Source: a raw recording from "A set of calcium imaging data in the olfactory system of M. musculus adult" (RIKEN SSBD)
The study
The authors use in vivo two-photon GCaMP imaging in adult mice to record sensory neuron cell bodies, their axon terminals in olfactory bulb glomeruli, and mitral/tufted cells, comparing activity during nasal airflow and during odors.

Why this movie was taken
It is one trial (field posterior4, trial 4, airflow rate 100, probably mL/min) of a series repeating airflow at several rates (50, 100, 200, 300 among the listed files) on the same field. It shows mitral/tufted cell dendrites in glomeruli of the olfactory bulb, labelled with GCaMP (variant not recorded; brighter when calcium rises). Both panels show the same 509 x 509 µm field, 1.99 µm per pixel. Left: gray fluorescence. Right: dF/F against the mean of 0-9 s (black no change, red +30%, yellow +80%, white +150% or more, blue -25%, cyan -50%). 104 frames, 0.429 s apart, 3-frame running mean, 0.0 to 44.2 s. Airflow times are not recorded; onset near 13 s is only inferred from other trials, and the end is unknown. Sniffs are not resolved, fast flicker may be aliasing, and motion and bleaching are uncorrected.

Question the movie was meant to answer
Does glomerular calcium change during nasal airflow at this rate and, if so, where, when and in which direction?

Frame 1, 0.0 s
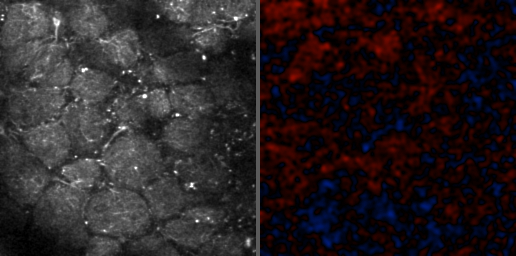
Mitral and tufted cells, the output neurons of the olfactory bulb, spread their apical dendritic tufts inside glomeruli, which appear here as more than twenty rounded, finely textured territories, roughly 50 to 125 µm across. The dark seams between them are probably occupied by unlabelled juxtaglomerular cells, glia and vessels, while the bright thin processes crossing or entering some territories are probably dendritic trunks. From other work, each glomerulus collects axons of sensory neurons expressing one odorant receptor type. Those axons release glutamate onto the tufts, while local interneurons and sensory-terminal presynaptic inhibition restrain the response. Many sensory neurons also respond to mechanical force, so airflow alone could excite some glomeruli, and lateral inhibition could suppress others. GCaMP reports the net dendritic calcium.

The trial is still in its presumed pre-airflow period, and the tufts are near their resting calcium level. Deviations from the baseline mean are weak and patchy: several glomeruli sit slightly above it, while a group of large ones at the opposite end of the field sits slightly below. This could be spontaneous or breathing-driven activity, but noise and slow drift would look similar. The small dip along a bright trunk beside the large central glomerulus may be only tissue motion.

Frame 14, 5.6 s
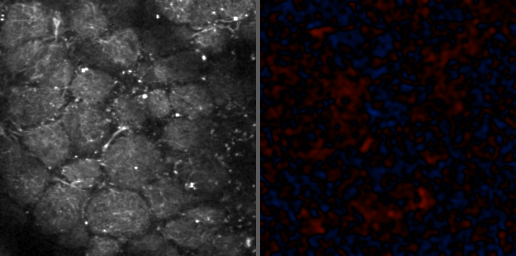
The mitral/tufted tufts are still in the presumed pre-airflow period. Their calcium wanders weakly around rest, and no sustained response has begun. The broad early elevation fades within about 2 s, and many tufts then sit slightly below the baseline mean before returning close to it. Because that mean spans 0-9 s, early lows and later highs partly balance by construction.

Some fluctuations follow single glomeruli, which uniform noise would not explain. One dim, centrally placed glomerulus rises weakly near 2.6 s and is back near baseline by 3.9 s. The glomerulus with bright branching dendrites slips from above to below its mean over about 4 s, while two large glomeruli that began low recover only by 5.6 s. Tufts sharing one sensory input, coupled electrically and by glutamate spillover in other studies, probably fluctuate together, perhaps with breathing, although slow tissue movement remains possible.

The bright trunk's dip has reversed sign, favouring motion there over calcium.

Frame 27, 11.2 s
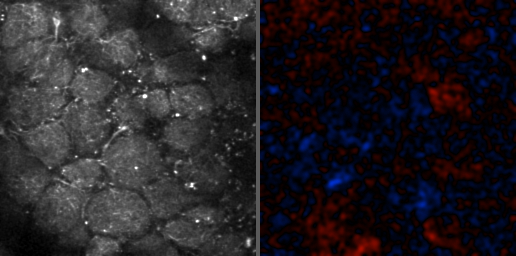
Individual glomeruli now show clear, slow calcium transients before the inferred airflow onset, so mitral/tufted dendrites are not quiet at rest. The strongest fills one round glomerulus and a smaller one at the nearby field edge: both rise from about 6 s, peak near 8.6-9.4 s at roughly +15% and +25% respectively, and weaken by 11.2 s. The large glomerulus beside them stays near baseline, which argues against a shared brightness drift. The tufts with bright branching dendrites rise after an adjacent glomerulus, peak around 9.4-10.3 s, then subside.

Other glomeruli diverge. One beyond the large glomerulus switches from elevated to below its mean by 10.3-11.2 s, and a small central one dips while its immediate neighbour brightens. Changing breathing, stray odor or spontaneous bursts probably drive the rises, and interglomerular inhibition might contribute to the dips. An earlier airflow onset is unlikely, because the changes stay small and staggered. The narrow dips along dendritic trunks and glomerular borders more likely reflect tissue motion.

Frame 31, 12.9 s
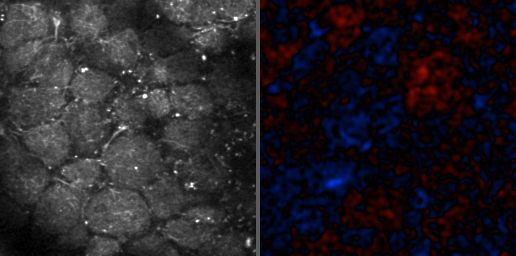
Mitral/tufted activity is still turning over glomerulus by glomerulus, with no field-wide response as the inferred airflow onset approaches. The tufts that led the previous transients quiet down: the strongest round glomerulus slips just below its mean by 12.0-12.9 s, and its edge neighbour fades toward baseline. The large glomerulus beside them rises slightly, while the one beyond it recovers only partly from its dip.

Elsewhere, elevated calcium in one glomerulus near the small bright round one persists to 11.6 s, then weakens as the adjoining dim glomerulus and the small one rise by 12.4-12.9 s. A peripheral territory peaks near 12.4 s at only about +10%, while its neighbour, raised with it at 11.6 s, is falling and ends below baseline. A central glomerulus and a more superficial-looking branching tuft also stay low.

Staggered sensory input or intrinsic bursting probably drives the rises. Lateral inhibition could explain the opposing neighbours, but changes this small could also be decay, noise or slow motion. The persistent narrow dips along trunks still suggest motion.

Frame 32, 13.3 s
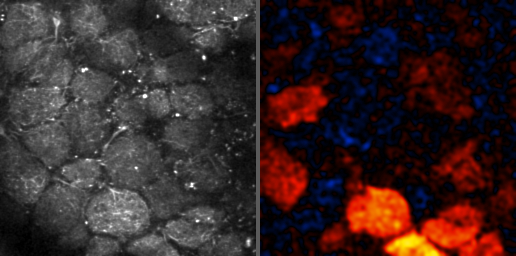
A subset of glomeruli is now strongly and almost synchronously excited, unlike the slow, staggered transients before. Within one displayed frame, mitral/tufted tufts in a large glomerulus that was barely above baseline rise to about +45%, and those in its neighbour at the field edge reach about +70%. A textured glomerulus nearby rises by about +40%, two along the opposite flank by nearly +20%, and a dim one by about +15%. Fine dendrites and a trunk-like process entering the large glomerulus brighten too, so calcium probably rises throughout the tuft.

The response stops sharply at glomerular borders, leaving several direct neighbours near baseline. That argues against motion or a global brightness change and fits separate sensory inputs. In other work, airflow without added odor drives about half of glomeruli, by amounts that differ between them [PMC13116878], so sensory axons excited mechanically or by trace odor probably release glamate together here. A chance sniff is unlikely, because five other trials of this field start at this same time. The running mean may blur the true onset and underestimate its size. No widespread new suppression accompanies it; most dips were already present.

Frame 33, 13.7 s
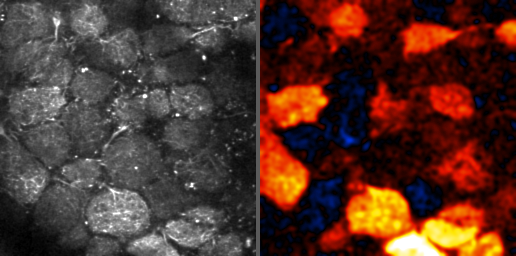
The excitation is both strengthening and recruiting more glomeruli. The tufts that led now climb further: the edge glomerulus reaches about +140%, the textured one about +100%, the large one about +65%, and the opposite flank almost +50%. Several glomeruli near baseline or slightly below it 0.4 s earlier join at about +25-40%, including the small textured one near the centre and a dim, tapering one whose low resting fluorescence may exaggerate its percentage. Its signal continues weakly along a process, consistent with calcium in a dendrite.

The staggered recruitment probably reflects differences in receptor sensitivity, input strength or breathing phase. Raster scanning could contribute, but early and late responders also occur at similar scan positions. Smoothing makes part of the climb uncertain.

Alongside this, a few glomeruli, some adjoining strong responders, become more uniformly negative, though still by only about 2-5%. Interneurons driven by active glomeruli may be starting to inhibit them, although some were already low and slow drift remains possible. The dips along dendritic trunks do not deepen with them, which still favours motion there.

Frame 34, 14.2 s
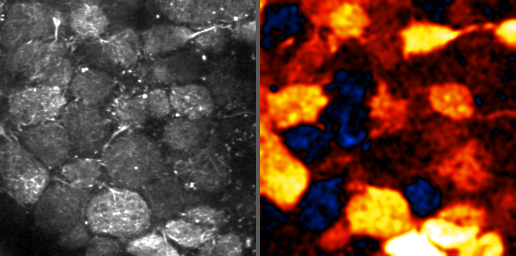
The excited glomeruli are now diverging in time course. In the large bright glomerulus and the small textured central one, mitral/tufted calcium is rising more slowly, near +75-80% and +35%. The dim tapering glomerulus, a late joiner, climbs from about +40% to +90%, and the tufts along the opposite flank reach about +60-75%. The brightest edge glomerulus is at or above the +150% display limit, so any further rise there is hidden. Calcium also rises along the process leaving the tapering tuft and along a separate thin fibre, which probably reflects spikes spreading through dendrites. Uneven sensory drive, local inhibition and indicator kinetics could all set these different slopes.

Suppression is also beginning to consolidate. At least four quiet glomeruli, several beside strong responders, now dip almost throughout their territories, but by only about 4-8%. That shape fits reduced calcium in whole tufts better than motion or uniform bleaching. Inhibition from interneurons or reduced sensory input could cause it. In other work, mitral/tufted suppression was nearly always matched by less glutamate input to the same glomerulus [PMC8059884]. Scattered light from active neighbours may mask part of the dip.

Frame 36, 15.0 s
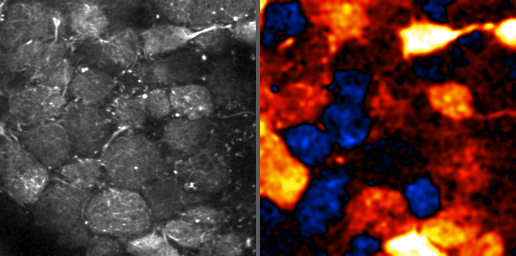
The early-excited glomeruli now split into transient and prolonged responders. Mitral/tufted calcium in the large bright glomerulus falls from about +77% to +27%, mostly within the first 0.4 s. One flank glomerulus drops in two steps from about +60% to +20%, while the flank tuft below it slips only to about +60%. The late-joining tapering tuft climbs to about +140% by 14.6 s and stays there, its process brightening with it, while a glomerulus at the nearby field edge, slightly ahead of it, reaches the display limit. The small round glomerulus near the centre-right holds at +50-60%.

The fast decay suggests a brief burst of firing, probably ended by receptor adaptation, presynaptic inhibition of sensory terminals or the end of a sniff. Slower cells probably still receive input. A shared shutoff alone would not explain this divergence.

Two other tufts, one adjoining the tapering glomerulus and a branching one near the flank, rise only briefly to about +20% at 14.6 s, then fall back. Suppression in the quiet glomeruli deepens to about -10% even as some excited neighbours fade. Inhibition or lost drive may therefore outlast its trigger, although less scattered light from those neighbours could also unmask the dips.

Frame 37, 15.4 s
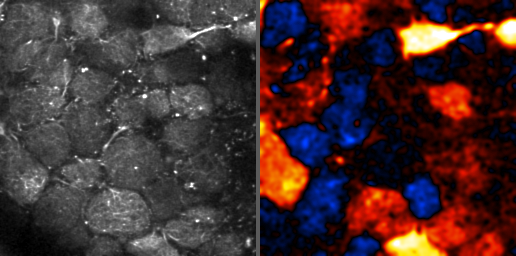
Decay is now the dominant trend, spreading to most excited glomeruli, while the most strongly driven ones hold on. Mitral/tufted calcium in the small round centre-right glomerulus, which had held near +50-60%, falls to about +35%, and the thin fibre running from near it fades too. Several other responders drop to roughly +25-30%, the upper flank glomerulus to about +10%. The tapering tuft, its process and the field-edge glomerulus stay near the top of the scale but stop climbing, so their drive has probably passed its peak, though saturation hides the detail. A beaded process beside the fading territories stays elevated, perhaps a dendrite with slower calcium clearance, although motion could contribute.

Negative signal recruits new territory more than it deepens where it already existed. The glomerulus adjoining the tapering tuft, raised to about +20% only 0.9 s earlier, and part of a weakly raised branching region fall below baseline, so excitation there gives way to suppression. Because the tapering tuft is still bright, losing its scattered light cannot explain its neighbour's dip. Delayed interneuron inhibition is plausible, as is withdrawal of sensory input.

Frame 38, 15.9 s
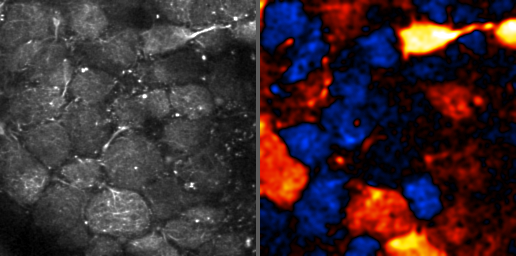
The large bright glomerulus reverses its decay while most other responders keep losing calcium, so its early fall was not a final shutoff. Its mitral/tufted tufts climb from about +26% to +33% across the territory, and to about +65% where dendrites enter from its upper border. Because the running mean smooths the signal, the true rise is probably sharper. A new sniff or renewed burst of sensory input could re-excite these cells, which weakens receptor adaptation as the sole reason for their first decay. Motion may add to the peak at the dendritic entry, but less easily to the whole-tuft rise.

Its edge neighbour falls to about +75%, the small round centre-right glomerulus to about +20%, and the lower flank tuft to under +40%, while the tapering tuft declines more slowly, to about +115%. Meanwhile, weak dips spread and join among central and upper glomeruli. This fits lingering inhibition or withdrawn sensory drive, though slow drift could contribute where dips are faintest.

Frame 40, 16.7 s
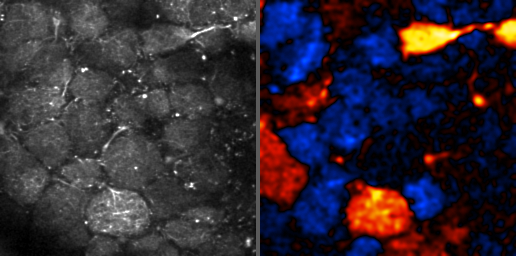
Two adjacent glomeruli that were excited together now run in opposite directions. Mitral/tufted tufts in the large bright glomerulus keep regaining calcium, reaching about +45% almost throughout, while those in the edge neighbour collapse from about +75% to +20%. A whole-tuft rise sustained over several frames fits renewed sensory drive or bursting specific to that glomerulus, and a shared sniff would need unequal local gain to explain the split.

The small round centre-right glomerulus returns close to baseline, but a compact body roughly 20 µm across at its border brightens to about +80% at its centre. A faint process runs from it toward the tapering tuft's dendrite, so it is probably a tufted-cell soma. It brightens just as that tuft fades, so it may not share that tuft's drive. Another spot with a short process, probably also a cell, brightens as its surroundings fade.

The tapering tuft falls to about +80%, the lower flank tuft to +20%, and the upper one stays near +10%. Dips of about 10-20% merge across central and upper glomeruli, consistent with lingering inhibition or lost drive, though drift may contribute.

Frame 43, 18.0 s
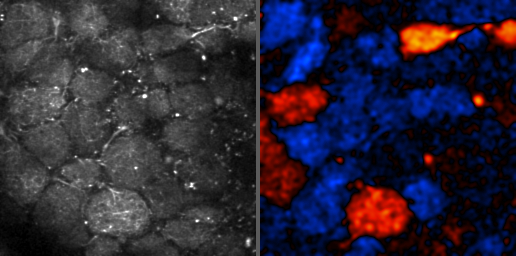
Decline now dominates again, but one flank glomerulus is being re-excited against the trend. Its mitral/tufted tufts go from a patchy +10% to about +20% across nearly the whole territory, while the flank glomerulus below it slips toward +12%. Renewed sensory input or local bursting probably drives this rise, since motion would not fill the tuft so evenly.

The large bright glomerulus holds its second peak until about 17.2 s, then falls to roughly +28%. Its two peaks are nearly 3 s apart, longer than a typical mouse sniff cycle, which favours slower bursting or fluctuating drive, though aliasing remains possible. The upper flank glomerulus is rising as the bright one falls, so the two do not share one equal, in-phase input. The tapering tuft falls to about +53% and its process loses most of its signal. The probable tufted-cell soma peaks near 16.7-17.2 s and then falls more slowly, so its link to that tuft remains uncertain.

The small round centre-right glomerulus and its neighbour drop to about -10%. This undershoot after excitation fits lingering inhibition or reduced resting drive.

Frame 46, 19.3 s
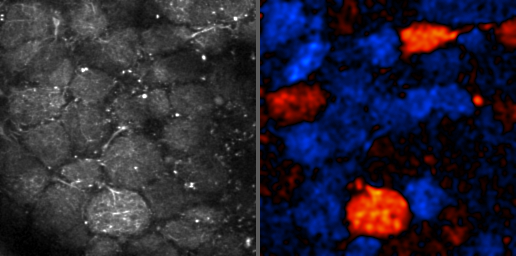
The large bright glomerulus is being excited a third time while nearly every other responder keeps losing calcium. Its mitral/tufted tufts dip to about +25% at 18.4 s, then climb to about +40%, and to about +55% where dendrites enter at the upper border. The rise fills the territory, so motion cannot explain most of it. Two troughs now lie 3 s apart, at about 15.4 and 18.4 s, which strengthens the case for slow, glomerulus-specific bursting or repeatedly renewed sensory drive. Aliased rhythmic input remains possible.

The lower flank glomerulus decays from about +12% to patchy, near-baseline signal. The upper one peaks near +20% as the bright one bottoms out at 18.4 s, and weakens as it recovers. The tapering tuft, the field-edge glomerulus and the probable tufted-cell soma also dim, the edge glomerulus fastest.

Most suppressed glomeruli stay low. The dip between the lower flank and bright glomeruli eases only slightly, perhaps as inhibition wanes, although drift could contribute. Inhibition simply tracking the bright glomerulus would have deepened it.

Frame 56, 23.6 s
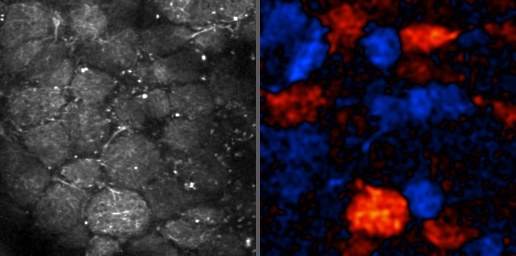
The large bright glomerulus keeps cycling rather than shutting off: mitral/tufted calcium peaks near 20.2 s at about +45%, sags to +30% by 21.4 s, rebounds to +50% at 22.7 s and eases again. The upper flank glomerulus swings nearly opposite, reaching about +22% at 21.0 s as the bright one sags, which argues against one equal, in-phase input. In other trials at this rate, the bright glomerulus peaks within about 1 s of the same times, so free-running breathing is unlikely. Bursting reset by the stimulus, or rhythmic drive locked to the trial, fits better.

The tapering tuft declines slowly, while the probable tufted-cell soma brightens again to about +50% near 21 s, then fades; the two are therefore not simply driven together. A second wave recruits other glomeruli: one near the upper border rises gradually to about +20%, while by 23.6 s a textured one reaches about +15%. A different field-edge glomerulus from the first-wave leader, the one active before airflow, crosses from below to above baseline. Renewed sensory drive or release from inhibition could explain this.

Faint central suppression lifts, but discrete dips persist. The one beside the bright glomerulus barely follows its cycles, suggesting tonic inhibition or lost input.

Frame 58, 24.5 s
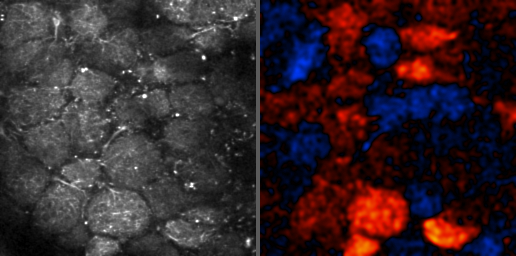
The second wave now becomes a rapid, partly synchronous re-excitation of glomeruli that had gone quiet or been suppressed. Mitral/tufted calcium in the second edge glomerulus rises from about +13% to +47% in two steps. The textured glomerulus climbs from about +15% to +40%, and a small one beside the tapering tuft from about +10% to +35%. Central glomeruli and the large one on the bright glomerulus's other side rise more weakly, to about +10-15%. A change in airflow probably alters sensory input to several glomeruli together: in other trials of this field the second edge glomerulus rises at this same time. In trials at 200 and 300, the first-wave edge glomerulus stays excited until now and then collapses. That is what an end of airflow would produce, although the valve time is unrecorded.

The input is not shared equally: the bright glomerulus eases to about +30%, its entering dendrites dim, and the upper flank glomerulus and tapering tuft also weaken.

Suppression does not deepen with this recruitment. The dip between the bright and textured glomeruli shrinks even as the textured one surges, which weakens simple neighbour-driven inhibition; the central suppressed band persists, arguing against uniform brightening.

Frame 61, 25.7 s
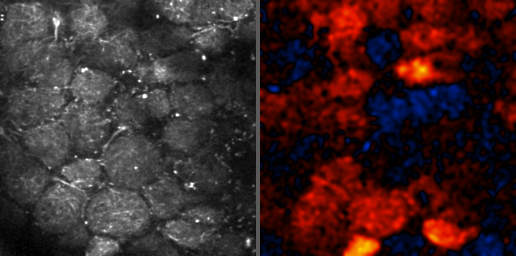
The second wave is now moving between glomeruli rather than growing everywhere. Mitral/tufted calcium in the second edge glomerulus climbs to about +60%, and in the small one beside the tapering tuft to about +50%. The textured glomerulus levels off near +40% by 24.9 s, then falls to about +35%, and the large bright glomerulus declines steadily to about +20%. Inputs renewed together thus still end separately, probably through local differences in sensory drive or inhibition.

Weaker excitation spreads to the large glomerulus on the bright one's other side and the small one above it, both now near +15%, and to the upper-border glomerulus, near +30%.

Several suppressed tufts recover: the dip between the bright and textured glomeruli gives way to a weak rise around its rim, and two along the opposite side of the field fade, one mostly after 25.3 s. Waning inhibition or returning input could do this, although a brightening trunk nearby suggests focus drift contributes. The central band and the round glomerulus above it stay low, so suppression is lifting selectively.

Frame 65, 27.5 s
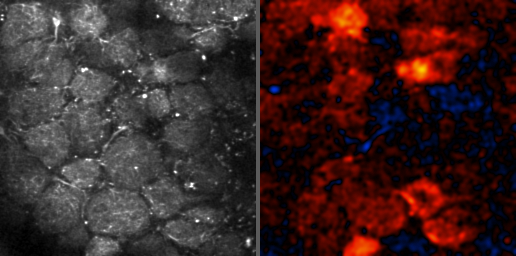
Excitation is moving into a glomerulus that was recently suppressed. The mitral/tufted tuft between the large bright and textured glomeruli climbs steadily to about +20%, and to +25-35% along its rim. Its rim and a border process lead, while its centre rises from slightly negative to about +10%. This overshoot favours returning excitatory input over waning inhibition alone. The ring could reflect dendrites or synapses driven unequally within the glomerulus, although focus drift may sharpen the border process.

Its two neighbours decline meanwhile: the bright glomerulus to about +13%, the textured one to about +20%. The second edge glomerulus also weakens, so competition between adjoining glomeruli is possible but not needed.

The upper-border glomerulus surges to about +43%, mostly between 26.2 and 27.0 s, and the nearby round one loses most of its dip by 26.6 s. Shared renewed input could do both. The central suppressed band shrinks into two patches, while the small glomerulus beside the tapering tuft holds near +50%.

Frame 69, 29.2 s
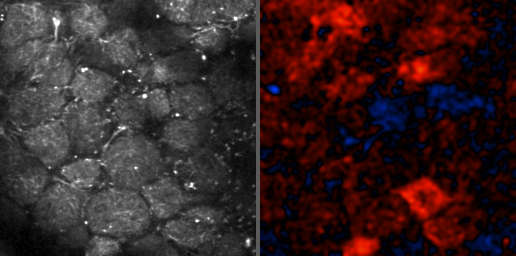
The second wave is now ebbing almost everywhere, while the glomerulus that joined last sustains its excitation. Mitral/tufted calcium in the upper-border glomerulus falls from about +43% to +24%, and in the small one beside the tapering tuft from about +50% to +28%, mostly after 27.9 s. The second edge glomerulus and textured one weaken too, and the large bright one drops to about +7%, its smallest response since the inferred onset.

The tuft between those last two holds near +20%, and its hollow centre shrinks as its border process loses its lead. Calcium is thus becoming more even across the tuft, which favours input spreading through the glomerulus over focus drift at its rim.

Suppression regains a little ground centrally: one patch again fills most of a glomerulus, though only to about -8%, so its earlier recovery was incomplete. Withdrawn sensory drive or lingering inhibition probably explains this, although fading neighbours also contribute less scattered light. A branching tuft on the opposite flank rises weakly to about +15%.

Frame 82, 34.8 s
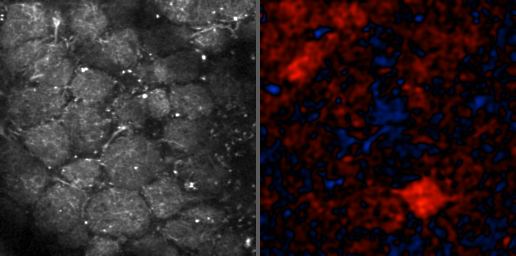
The second wave has mostly died out, leaving activity concentrated in a few glomeruli with independent time courses. Mitral/tufted tufts in the textured glomerulus fall below +10% by 30.0 s and reach baseline by about 32 s. The second edge glomerulus and the small one beside the tapering tuft fade more slowly, to about +5-10% by 33 s. The large bright glomerulus shows only weak, patchy signal, without another clear peak, so its bursting or rhythmic drive has probably waned.

The late joiner slips from about +25% to +16% by 32-33 s, then recovers to +25%, so continued sensory drive or recurrent excitation probably sustains it unevenly. Its hollow centre returns near 33 s and refills by 34.8 s, so the earlier evening-out was not a one-way spread of input. Meanwhile, the branching flank tuft strengthens to about +20%, mostly after 31.8 s.

Suppression also shifts: the round upper glomerulus dips throughout at 31.8 s, then partly recovers, while one central patch eases and another weakens before returning. These dips are only about 5-10%, but their separate cycles fit local inhibition or fluctuating input better than bleaching.

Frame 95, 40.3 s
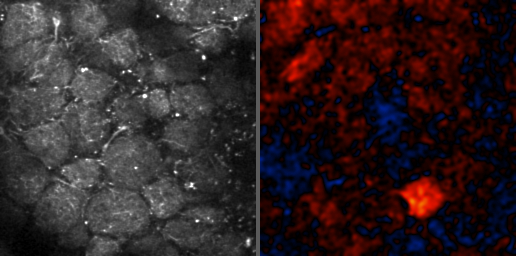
The late-joining glomerulus is strengthening while its direct neighbours stay near baseline. Its mitral/tufted tuft climbs to about +30% by 35.6 s and stays near +25-35%, now filled throughout, with its core near +40%. More than 10 s of elevation far outlasts GCaMP decay, so firing must be ongoing, probably through steady sensory drive or recurrent dendritic excitation. The branching flank tuft also persists, near +15-20%.

Other glomeruli join only briefly. An upper one with bright branching dendrites rises to about +15% at 36.5 s; the large round one that was active before airflow reaches about +15% at 37.3 s. A central one follows at 37.8-38.6 s, and all then fade. Such staggered, small transients resemble the pre-airflow activity, so they could be spontaneous.

The central suppressed patch nearly vanishes by 37.8 s and then returns, while a dim glomerulus at the flank edge dips by about 5-10% from 38.6 s. The nearby trunk's dip disappears too but does not return with the patch, so motion alone cannot explain the suppression; fluctuating inhibition or sensory drive is more likely.

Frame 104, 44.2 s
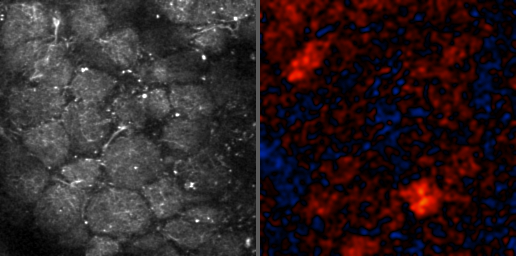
The network ends the trial still active in patches, with two glomeruli clearly elevated and no sign of a common shutoff. The late joiner's mitral/tufted tuft holds near +25-35%, slightly patchier, so its drive continues. The branching flank tuft contracts to one bright end by 41.2-42.1 s while the corner glomerulus beside it and the upper branching one are weakly raised, then refills to about +20%. This alternation could reflect shifting sensory drive or local inhibition. The second edge glomerulus, active before airflow and in the second wave, also rises again to about +15%.

The central suppressed patch fades by 42.9 s and only partly returns, while the dim flank-edge glomerulus stays slightly low. The trunk's dip did come back, at 41.2-42.9 s, and outlasts the patch, so motion recurs but does not track the suppression.

Across the trial, a selective, nearly synchronous excitation at the inferred onset, with suppression in other glomeruli, is the best candidate for an airflow response. The onset and the later wave recur at the same times in other trials of this field, so both are probably tied to the stimulus. The late tufts rise after the wave there too but persist to varying degrees, so the stimulus alone does not set how long they last.

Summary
Mitral and tufted cells receive sensory axon input in their glomerular tufts, and local interneurons restrain them; GCaMP reports the net dendritic calcium. Before 13 s, single glomeruli showed slow, staggered transients of up to about +15-25%. At 13.3 s a subset fired almost together, more joined by 13.7 s, and the strongest reached +150% or more. Response borders followed glomeruli, fitting separate receptor inputs. Other tufts, some after a brief rise, sank gradually to 10-20% below baseline by about 17 s, through interneuron inhibition or lost sensory drive.

Time courses then diverged. Many responders faded by 16.7 s, the tapering tuft outlasted them, and one large glomerulus peaked repeatedly until about 23 s. A second wave at 23.6-27.5 s recruited a partly different set, including a second edge glomerulus that had been suppressed. Most activity faded by 33 s, but two glomeruli stayed elevated to 44.2 s.

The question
Largely answered. Glomerular calcium changes sharply at the inferred airflow onset, in both directions. Comparing 12.9 s with 13.3-14.2 s shows strong excitation in the large bright glomerulus, its edge and textured neighbours, the opposite flank and, slightly later, the tapering tuft. Suppression in other glomeruli starts at only 4-8% and is clearest at about 17-22 s. Whole-field sideways motion stayed below about 1 µm, and the borders and opposite signs argue against motion or bleaching as the main cause.

Five other trials of this field, at rates 50 to 300, show the same onset, a similar set of responders and a second wave from about 23-24 s. At 200 and 300 the first-wave edge glomerulus stays bright until then and collapses. The airflow therefore probably lasts about 10 s, and the second wave is probably a response to its end. Valve times are unrecorded, so this is inferred, and trace odor in the air could contribute. Single trials at other rates suggest rate dependence, but too few to establish it.

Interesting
1. Some glomeruli suppressed at 15-23 s became excited in the second wave: two beside the large bright one and another at the field edge (25.7, 27.5 s). The sign change recurs across trials; the cause is a guess. It could be rebound from inhibition or sensory input returning when airflow ends. In other work, mitral/tufted suppression was nearly always matched by reduced glutamate input [PMC8059884], so lost drive deserves equal weight. Varying airflow duration with recorded valve timing, glutamate imaging and GABA receptor block would separate these.

2. The large bright glomerulus peaked about every 2.5-3.5 s (near 14, 17, 20 and 22.7 s), and the upper flank glomerulus swung nearly opposite. The large one peaks within about 1 s of the same times in most other trials, which makes free-running breathing unlikely. Bursting reset by airflow onset, or an aliased rhythm locked to the trial, could explain it. Confidence is good for the peaks and low for the mechanism. Faster imaging with respiration and airflow recording would test this.

3. A probable tufted-cell soma, with a faint process toward the tapering tuft's dendrite, brightened at 16.7 s and again near 21 s while that tuft steadily faded. Its shape suggests a link, but its timing does not support shared drive. Confidence in the connection is low; a z-stack or single-cell dye filling would trace it.

